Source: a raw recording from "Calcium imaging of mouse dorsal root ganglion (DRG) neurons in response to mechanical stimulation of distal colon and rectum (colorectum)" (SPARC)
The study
The authors image ex vivo mouse ganglia still connected to the colorectum, stimulate the gut mechanically (distension, mucosal shear) and chemically, and map where responding sensory neurons lie across spinal levels.

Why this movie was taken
It is one of many recordings made to survey colorectal afferents ganglion by ganglion, not chosen for its content. It shows the L2 ganglion of mouse 20200910 (saline group; sex and age not given). VGLUT2 sensory neurons express GCaMP6f (brighter when calcium rises); only a small share of a ganglion's neurons serve the colon. The file name indicates graded colorectal distension, 15 to 60 mmHg; onset times are not recorded. "Lyr1" is probably a focal layer (unsure). Widefield. Left: fluorescence, reduced in size. Right: same field, aligned, each spot's rise over baseline relative to its surroundings (black none, white 5%), lightly smoothed in space and time. It hides field-wide changes; movement, focus shifts or debris can light it up, and rings or crescents during shifts are probably dust. 106 of 211 frames kept, so brief events may be missed. No time stamps (complete recordings last about 30 to 35 s) or scale.

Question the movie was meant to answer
Do any neurons in this ganglion change calcium during colorectal distension, and if so, which and when?

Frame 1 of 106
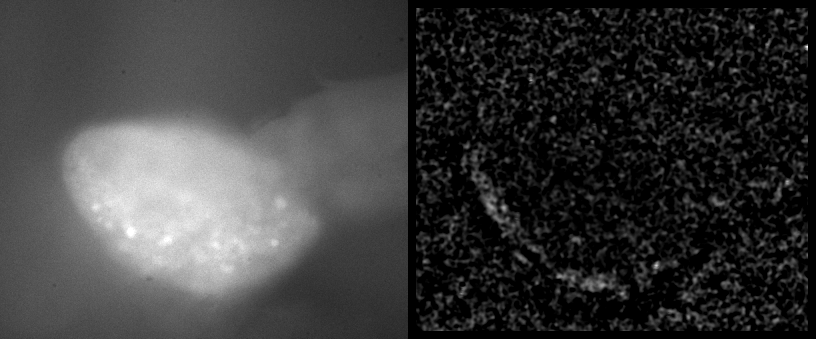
The system is an L2 dorsal root ganglion, a cluster of sensory cell bodies still wired to the colorectum. Each neuron is pseudounipolar: one branch runs to the periphery and the other toward the spinal cord. From other work, colonic afferents reach upper lumbar ganglia mainly through the lumbar splanchnic nerves. Distension stretches their endings in the gut wall, mechanosensitive channels depolarise them, and spikes travel to the ganglion. When spikes invade a soma, voltage-gated calcium channels open and GCaMP6f brightens, typically within a fraction of a second, then fades more slowly as calcium is cleared. Graded pressure can therefore separate low- from high-threshold afferents, though few L2 neurons should respond.

The ganglion now appears to be at rest. Its oval body glows diffusely, probably from many out-of-focus VGLUT2 neurons, and it joins a dimmer nerve or root trunk at one end. A scatter of brighter somata lies along one flank; they may hold more GCaMP6f or resting calcium, or simply be in focus, so brightness alone does not mark them as colonic. The rise map shows no convincing cell-sized response. Its weak band follows the ganglion's margin, which suggests slight tissue movement or a focus shift rather than a row of neurons firing together.

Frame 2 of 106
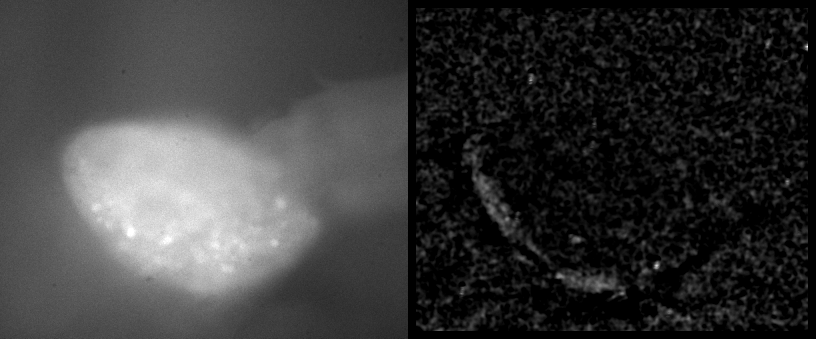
The ganglion still looks at rest, and it has not measurably moved since the first frame. The band of apparent rise along its free margin looks more continuous mainly because the map's smoothing in time is weakest on the very first frame. The band follows the tissue edge instead of breaking up into somata, so it probably records that the ganglion now sits slightly away from its average position in the recording. Specks outside the ganglion, at least one of them matching a dust spot, light up too, which no neuronal calcium signal could explain. Nothing here shows that distension has begun.

Two small spots within the ganglion are worth following. One faint spot coincides with an already bright soma in the cluster along the flank; the other, sharper one lies near the margin toward the trunk and was already weakly present. Spikes invading a soma could raise GCaMP6f this way, but a bright cell in better focus than average, or a dust particle, would look the same. A calcium response should stay cell-shaped and be independent of the tissue's position, so neither spot counts as one yet.

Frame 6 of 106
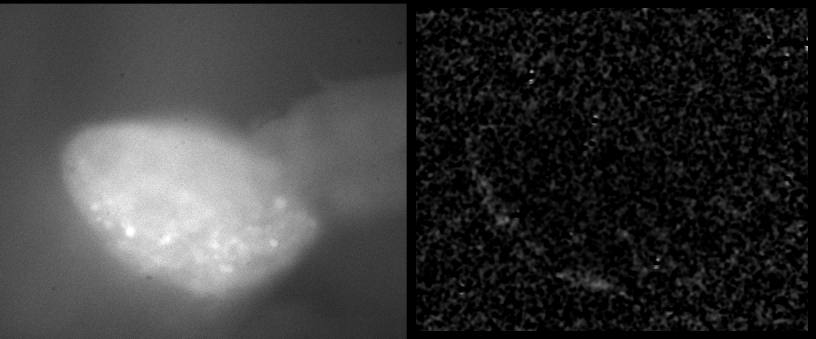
The ganglion starts to leave its resting position, and still shows no convincing calcium response. After holding still for the first four frames, it begins to slide sideways, across the line of the trunk and away from the flank with the bright somata, by about a quarter of a soma width so far. The apparent rise along its free margin fades along its whole length as it goes. Neurons clearing calcium would dim soma by soma at their own rates, so a common fade along the edge fits movement. The first pressure step probably causes it, pulling through the gut and nerve: in a second recording of this ganglion, at another layer, it starts to move at the same frame, as a programmed stimulus would make it. Bath flow would be unlikely to match so closely.

The faint spot on the bright flank soma fades together with the margin signal. This weakens the case for spiking, since a distension response should begin here rather than end. The sharper spot near the trunk, left open earlier, now looks like dust: it splits into paired dots just as specks outside the ganglion do, because realigning the moving tissue displaces dust fixed in the optical path.

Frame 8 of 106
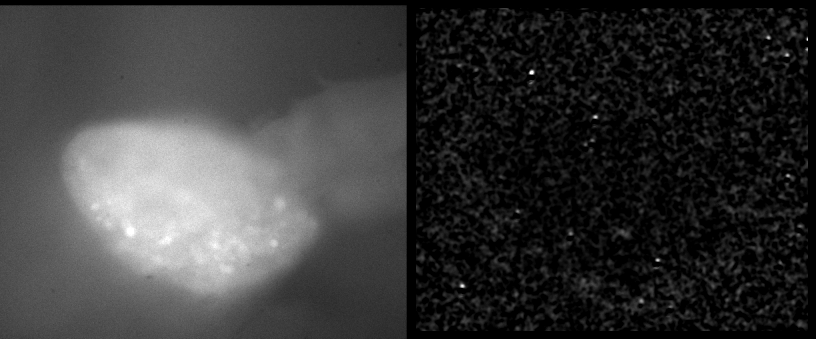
The ganglion completes its first displacement and comes to a stop about half a soma width from rest, still with no clear afferent response. The last of the rise along its free margin fades to a faint haze as it arrives. Meanwhile pinpoint signals sharpen together inside and outside the ganglion, many with a dark or fainter partner offset in much the same direction. That shared offset fits dust displaced as the moving tissue is realigned, so the brighter dots now appearing over the ganglion are not newly recruited neurons. If the move marks the first pressure step, this is when low-threshold afferents should start to fire.

One weak patch among the bright flank somata is different: it is broader and softer than the dust, and roughly cell-sized. However, it was already almost as strong from the first frames and barely changes while the ganglion moves. A neuron driven by the step should have jumped with it, so a slightly higher resting level in this cell is likelier; it remains only a weak candidate.

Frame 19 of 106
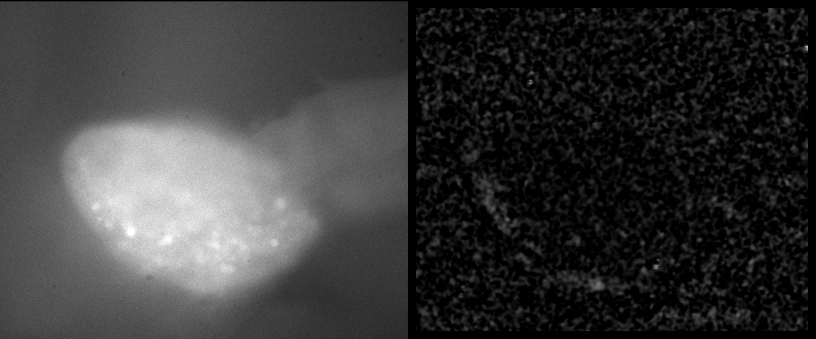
The ganglion holds its displaced position for about a dozen frames, then recoils within one frame close to where it started, without a convincing afferent response. During the hold the displaced dust pairs barely change. In the current frame most collapse or fade together, while a faint band returns along the free margin, much as at the start. Such a hold and sharp release is what one pressure step and its venting would impose through the gut and nerve, so the first step has probably ended; the pressure itself is not recorded.

The candidate among the bright flank somata stays faint, never builds, and declines slowly through the hold, with no change at the release. A distension response should have started with the hold and decayed after it, so slow drift or bleaching of this cell explains it better.

A new, roughly cell-sized patch glows at the lower margin. Because it appears within the returning edge band, movement is the likelier cause; a responding soma should keep glowing once the band fades.

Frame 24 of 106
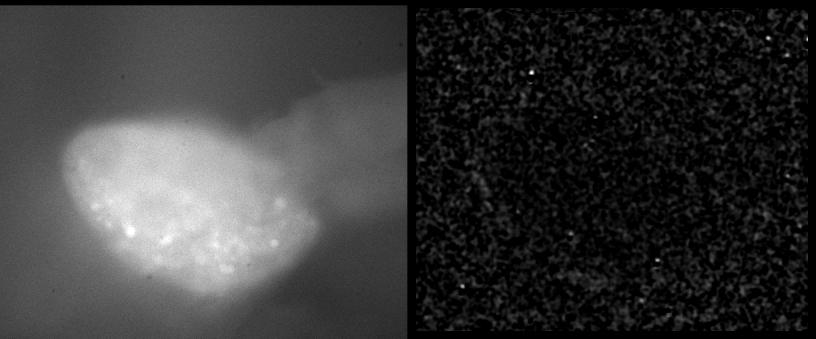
The ganglion rests for about five frames, then is displaced a second time, and the cell-sized patch at its lower margin fails the test set earlier. While the tissue rests, the band along the free margin strengthens. The patch loses its cell-like outline and blends into the band while the band is still strong, and it does not outlast it. A responding soma would more likely have stayed compact and decayed on its own time course, so position and focus of the tissue edge explain this better.

A faint patch on a bright flank soma also accompanies the band and disappears with it, much as one did early on. This soma looks brighter when the ganglion rests and dimmer when it is displaced, the opposite of what distension-driven spiking should do.

In the current frame the band abruptly drops to a trace as pinpoints sharpen inside and outside the ganglion. The ganglion moves in the same direction as before, and the move again coincides frame for frame with one in the second recording of this ganglion, so the next pressure step has probably begun.

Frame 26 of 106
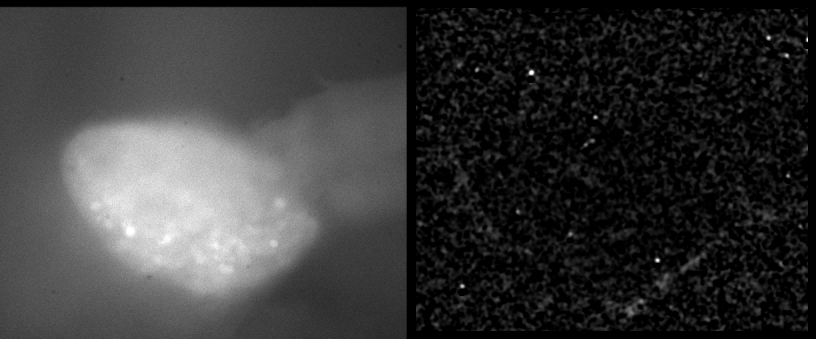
The ganglion moves a little further in the same direction and settles into its second displaced position, about two-thirds of a soma width from rest, with no convincing afferent response. As the remnant along the margin at the end away from the trunk weakens, a new band of apparent rise appears within a frame along the lower margin on the trunk side, then holds and narrows slightly. This stretch has few distinct somata, and the band follows the tissue edge. Its uneven lumps do not match recognisable cell bodies, so a group of neurons firing together is an unlikely explanation.

The displacement now exceeds the first one, and the ganglion also turns very slightly in the plane of view, by about a fifth of a degree. The turn changes the light along one margin differently from the other, so the switch of margin does not need a new direction of pull. A larger shift fits a higher pressure step, although the pressure is not recorded.

The bright flank somata show no sustained rise, and the broad faint patch near the lower edge disappears as the ganglion leaves rest.

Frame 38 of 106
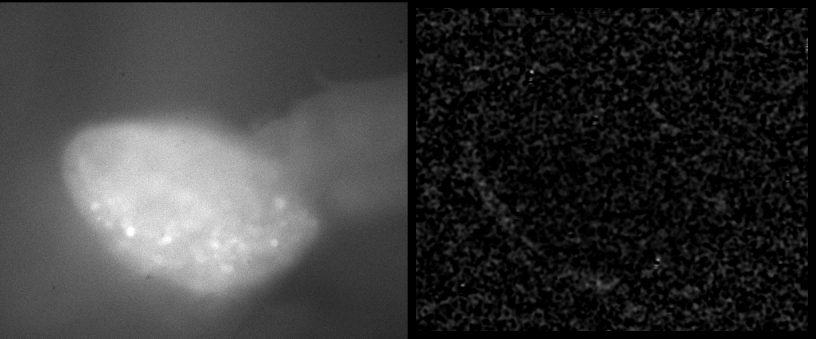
The ganglion holds its second displaced position for most of the interval and then recoils within one frame, still with no convincing afferent response. The band on the lower trunk-side margin weakens and strengthens again without breaking into somata, while a second faint band builds along the free margin. Apparent rises on two separated edges are hard to explain by sliding alone, and a slight rotation with some tilt or refocusing is probably involved too.

In the current frame the trunk-side band vanishes and the dust signals collapse together, inside and outside the ganglion. Calcium clearance would not extinguish dust, so the tissue has sprung back, much as it did at the end of the first hold. Two holds of similar length, the second larger, fit successive steps of a graded pressure programme.

The soft patch near the lower edge returns with the recoil, just as it did when the ganglion last came to rest, so it marks the resting position rather than a neuron. One flank soma brightens faintly for about five frames in mid-hold while the tissue is still, but by no more than ordinary flicker elsewhere in the ganglion, so it does not count as a response.

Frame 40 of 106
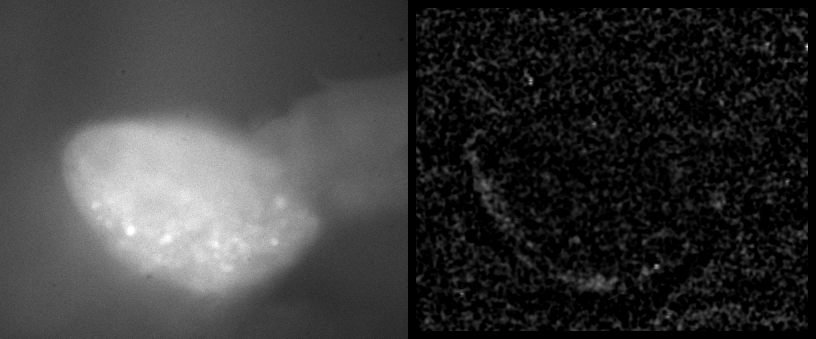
The ganglion completes its recoil and comes to rest where it began, with no convincing afferent response. The band along its free margin strengthens within a single frame and then holds, while the lower trunk-side margin turns slightly darker than its surroundings, the same pattern as in its earlier resting periods. The dust signals switch partner dots at the same step, and faint haze appears outside the tissue, which neuronal calcium cannot explain. The motion runs across the line of the trunk, back toward the flank with the bright somata, so the nerve or its surroundings seem to pull the ganglion sideways rather than along its axis.

The soft patch near the lower edge brightens with the band and stretches along the margin instead of rounding into a soma. One bright flank soma shows its faint rise again, as in both earlier rests, so its brightness follows tissue position rather than spiking.

Another weak, soft patch persists where the ganglion meets the trunk. No distinct soma is visible there, so it is probably also a position effect, though a deep, out-of-focus neuron is possible.

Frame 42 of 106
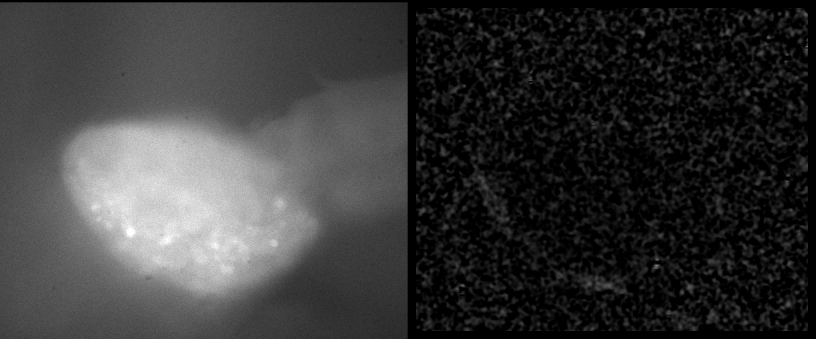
The ganglion rests for one more frame and then begins to move away for a third time, still with no convincing afferent response. The free-margin band drops to a short remnant as the tissue leaves rest, while the dark lower trunk-side margin evens out. Dust signals inside and outside the tissue weaken or split into dots at the same step, and the realigned image gains a blank strip along one border, the sign of tissue being shifted. Calcium clearance in neurons could explain none of these changes outside the tissue. A third pressure step is the likeliest cause, after a pause of about the same length as the last one.

The faint rise on the bright flank soma is still there just before the shift and fades with it, so its repeated pairing with rest makes distension-driven spiking unlikely. The patch at the trunk junction also fades away, weakening the idea of a deep responding neuron there. The lower-edge patch survives only as a weaker streak along the margin, which fits a position effect rather than one soma clearing calcium.

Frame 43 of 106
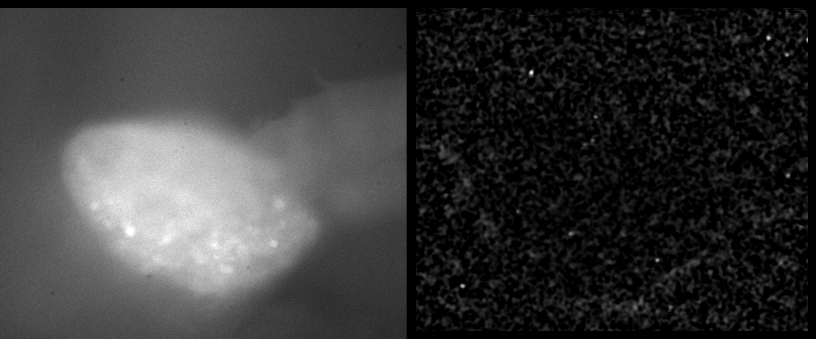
The ganglion jumps within one frame to its third displaced position, already slightly further from rest than during the second hold, and still shows no convincing afferent response. The blank strip along one border widens accordingly, to nearly a soma width of displacement. Each displacement so far exceeds the one before, as a pressure programme that climbs step by step would produce if the gut pulls on the ganglion.

The free-margin remnant and the lower-edge streak are lost within one frame, and a faint new line runs along the lower trunk-side margin, at or just outside the tissue edge. Neurons clearing calcium would more likely fade gradually and separately, and no somata are visible along that line, so an edge displacement fits better.

Dust signals sharpen into single dots inside and outside the ganglion together. One lies beside a bright flank soma, but it is smaller than the cell and appears with the others, so dust is likelier than spiking.

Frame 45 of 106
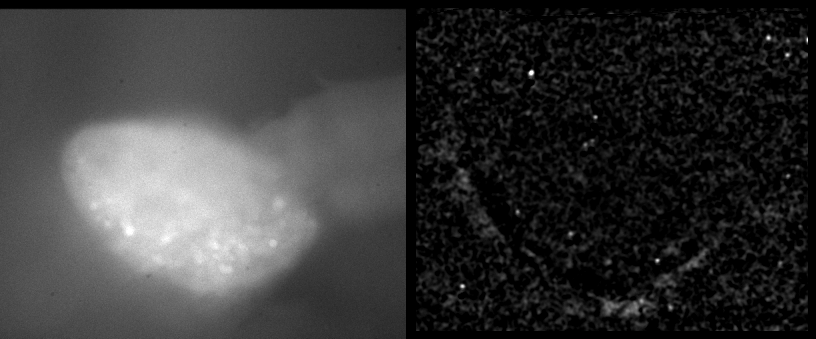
The ganglion settles into its third displaced position while also rotating slightly and probably tilting, and still gives no convincing afferent response. Within one frame, apparent rises strengthen along the free, lower and trunk-side margins together, with darker zones just inside them, and then hold. Light spreading along several edges at once does not fit a simple slide. The ganglion has turned by about a third of a degree, and the somata at the free end lose sharpness while those in the lower cluster gain it, as expected if one side leaves the focal plane and the other enters it. The dust signals barely move, which argues against another large sideways jump. Neurons firing together would brighten somata within the ganglion, not trace its outline.

Two faint, soft patches appear at the same step, one on a bright soma in the lower cluster and one beside a soma nearer the trunk. The first is roughly cell-sized and persists into the current frame, so a weak GCaMP6f rise with this pressure step is possible. Both arrived with the edge change, however, and better focus would brighten the lower cluster too, so they stay candidates unless they outlast it.

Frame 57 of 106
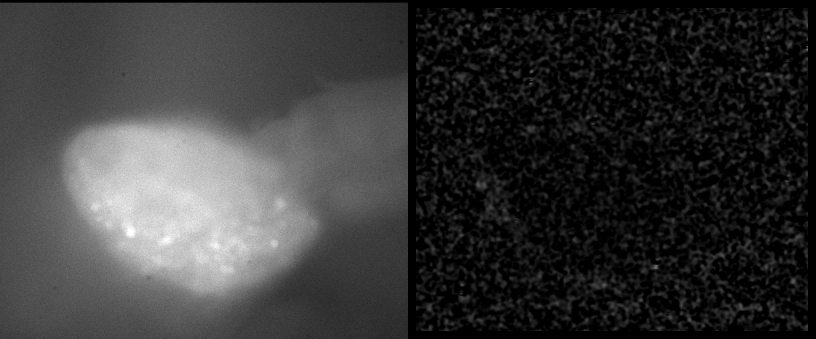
The ganglion holds its third displaced position for about 13 frames, then springs back close to rest over two frames, without a convincing afferent response. The bright edge bands and the darker zones inside them persist almost unchanged, then weaken and disappear together with the dust signals and the blank border strip. Neurons clearing calcium would fade individually and could not affect the dust or border, so recoil of the tissue is the likelier cause. It follows the same timetable as the first two holds, so the third pressure step has probably just been released.

The faint patch on the lower-cluster soma lasts through the hold but is lost with the recoil, and the one nearer the trunk is also gone. Both therefore fail the test set earlier. A weak response confined exactly to the step cannot be excluded, but the lower cluster also comes into better focus while displaced, which explains the patch without spiking.

The map is now unusually clean, with only faint haze at the free margin and lower edge, because the ganglion is passing close to its average position. No soma stands out, although GCaMP6f in a strongly fired neuron should still be decaying.

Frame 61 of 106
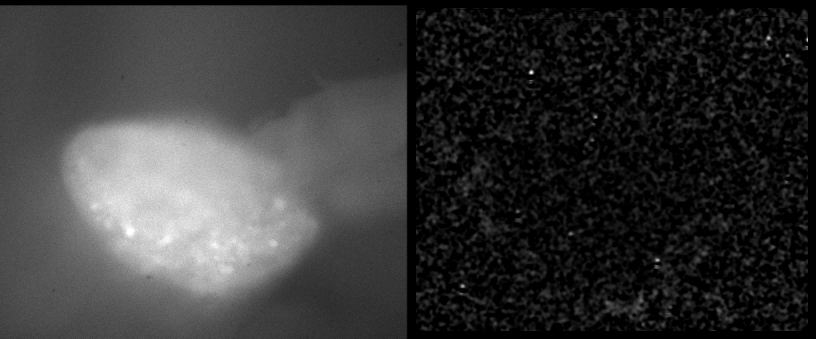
The ganglion settles the last short distance to rest, pauses, and is then displaced for a fourth time, still without a convincing afferent response. At rest the faint rises along the free margin and lower edge build together as before. In the current frame they collapse or move outward in one step, dust signals sharpen inside and outside the ganglion, and a blank strip returns along one border. Neuronal calcium could not affect the dust or border, so tissue displacement explains the sequence better.

The pause lasted about as long as the previous ones, and the second recording of this ganglion again moves at the same frame. A timed stimulus, most simply the next pressure step, fits this far better than spontaneous contraction or bath flow.

Two small neighbouring spots appear near bright flank somata at the inner end of the free-margin band, then vanish with it. Weak spiking in adjacent neurons is conceivable, but small shifts of bright cells are likelier because the spots belong to the resting position and do not begin with the step.

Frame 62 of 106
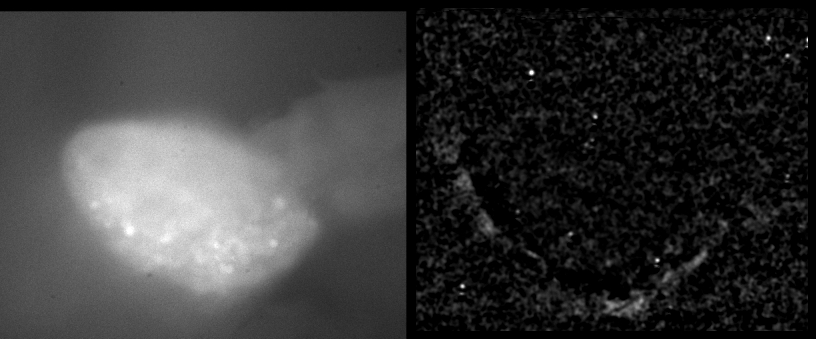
The ganglion reaches its largest displacement so far, about one soma width from rest, while also rotating and probably tilting, and still shows no convincing afferent response. Within one frame, apparent rises strengthen along the free, lower and trunk-side margins together, with dark zones just inside, and the blank border strip widens beyond anything seen earlier. The pattern repeats the third hold but is stronger. Four displacements in the same direction, each larger than the last, match the four rising steps of the distension programme, so this is probably the strongest, 60 mmHg, step. High-threshold afferents should be recruited by now if any are in view.

A short, thin arc sharpens just below the brightest flank soma. It follows the margin and does not fill the cell, so edge displacement or dust is likelier than a GCaMP6f rise. A faint, soft patch in the lower soma cluster arrives with the edge change, as it did in the previous hold, so it does not count as spiking.

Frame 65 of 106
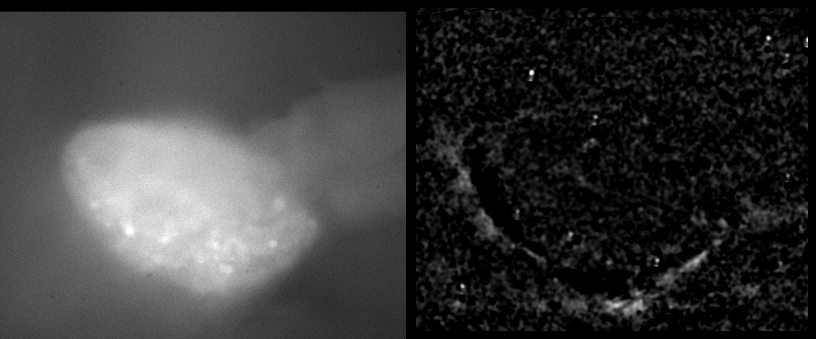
The ganglion stays in its fourth and largest displaced state and creeps slightly further, still without a convincing afferent response. The rises along the free, lower and trunk-side margins persist while the dark zones inside them become a little clearer, so this is a hold with slow creep rather than another large jump. Dust signals inside and outside the tissue split into pairs meanwhile, which supports a small additional shift. The ganglion has turned by nearly half a degree, and its free end is more blurred than in any earlier hold, so tilting adds to the edge signals.

The nerve or root trunk now seems to take part: a faint haze strengthens along its lower edge. Axonal calcium is conceivable, but the haze is diffuse and rises with the other edges, so ganglion and trunk probably move together. That fits tension passed along the nerve from the distended gut, although the movie does not show the pull itself.

A small, soft spot at the ganglion's tip beneath the trunk lasts the whole interval, but it lies in line with the edge band. A faint, broken ring beside the soma nearest the trunk does not fill a cell. Neither counts as spiking.

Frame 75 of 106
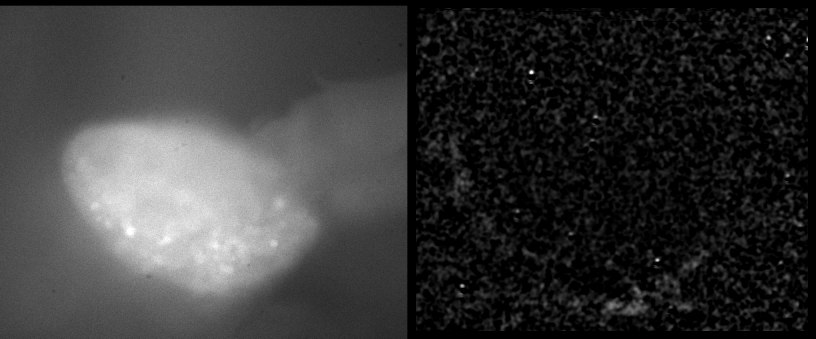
The ganglion holds its largest displacement, then abruptly springs part of the way back, still with no convincing afferent response. The edge rises and the dark zones inside them stay nearly constant until the last step, when most of both vanish, leaving faint haze at the lower and free margins. The blank border strip narrows but remains and the dust stays sharp, so the recoil is not yet complete.

The trunk haze and the spot at the ganglion's tip go in the same step, so axonal or somatic calcium is unlikely for either.

The movement now shows a clear programme. Four holds of about 13 to 15 kept frames began near frames 6, 24, 43 and 61, ended near 19, 38, 57 and now, and grew from about half a soma width to just over one. If this recording has the usual length, each lasted roughly 4 to 5 s, close to the four 5-s pressure steps this group has described (PMC6513768). The same four holds occur at the same frames in the second recording of this ganglion. The holds therefore probably mark 15, 30, 45 and 60 mmHg in order; perfusion or spontaneous gut contraction would not be expected to grow stepwise or repeat so exactly.

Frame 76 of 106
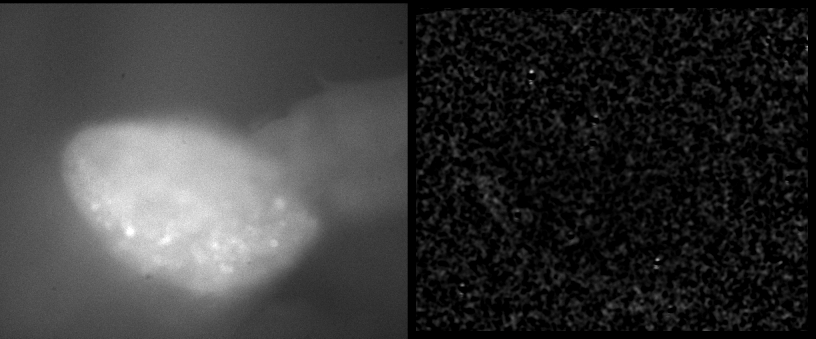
The ganglion continues its recoil towards the resting position, and no afferent responds. The haze at the lower margin and trunk side fades almost to background within one frame, and the dust signals inside and outside the ganglion dim or split into weak pairs. The border strip narrows again, which fits tissue sliding back. The release was therefore just caught midway in the previous frame, and now looks closer to the earlier recoils.

A faint streak appears just inside the free margin, near the outermost flank somata. It runs parallel to the edge, spans more than one cell and barely exceeds the flicker, so residual displacement or a slight tilt is likelier than several neighbouring neurons spiking weakly. No bright soma fills in as a compact GCaMP6f rise.

With the ganglion near its average position, a moderate somatic calcium rise should be easy to see. If the fourth hold was the 60 mmHg step, a neuron that fired strongly just before its release might still be glowing, so the absence counts somewhat against vigorous firing in the in-focus neurons.

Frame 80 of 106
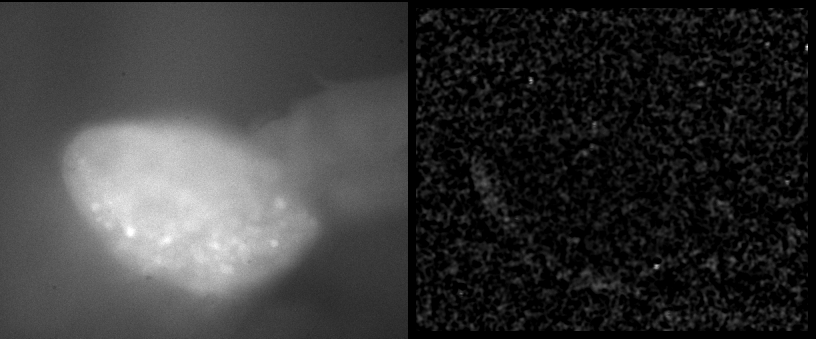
The ganglion pauses just short of its resting position after the last recoil, with no convincing afferent response. The faint streak near the outermost flank somata lengthens over the first two frames into a smooth band along the free margin, then holds. It never breaks into cells, so the streak was the resting edge band re-forming rather than weak spiking in neighbouring neurons. In each dust pair, inside and outside the ganglion, signal passes to the same-side partner over those frames, which confirms a small shared shift; after that the tissue hardly moves. The ganglion remains displaced by about a fifth of a soma width, so the gut, nerve or surrounding tissue has probably not fully relaxed after the largest pull.

In the current frame haze along the lower edge gathers into an elongated patch, wider than one soma. The same patch appeared in every earlier rest, so it belongs to the tissue's resting position.

A very faint patch appears over the last two frames at the ganglion's tip by the trunk. No distinct soma is visible there and it barely exceeds flicker, so it does not count as a GCaMP6f rise.

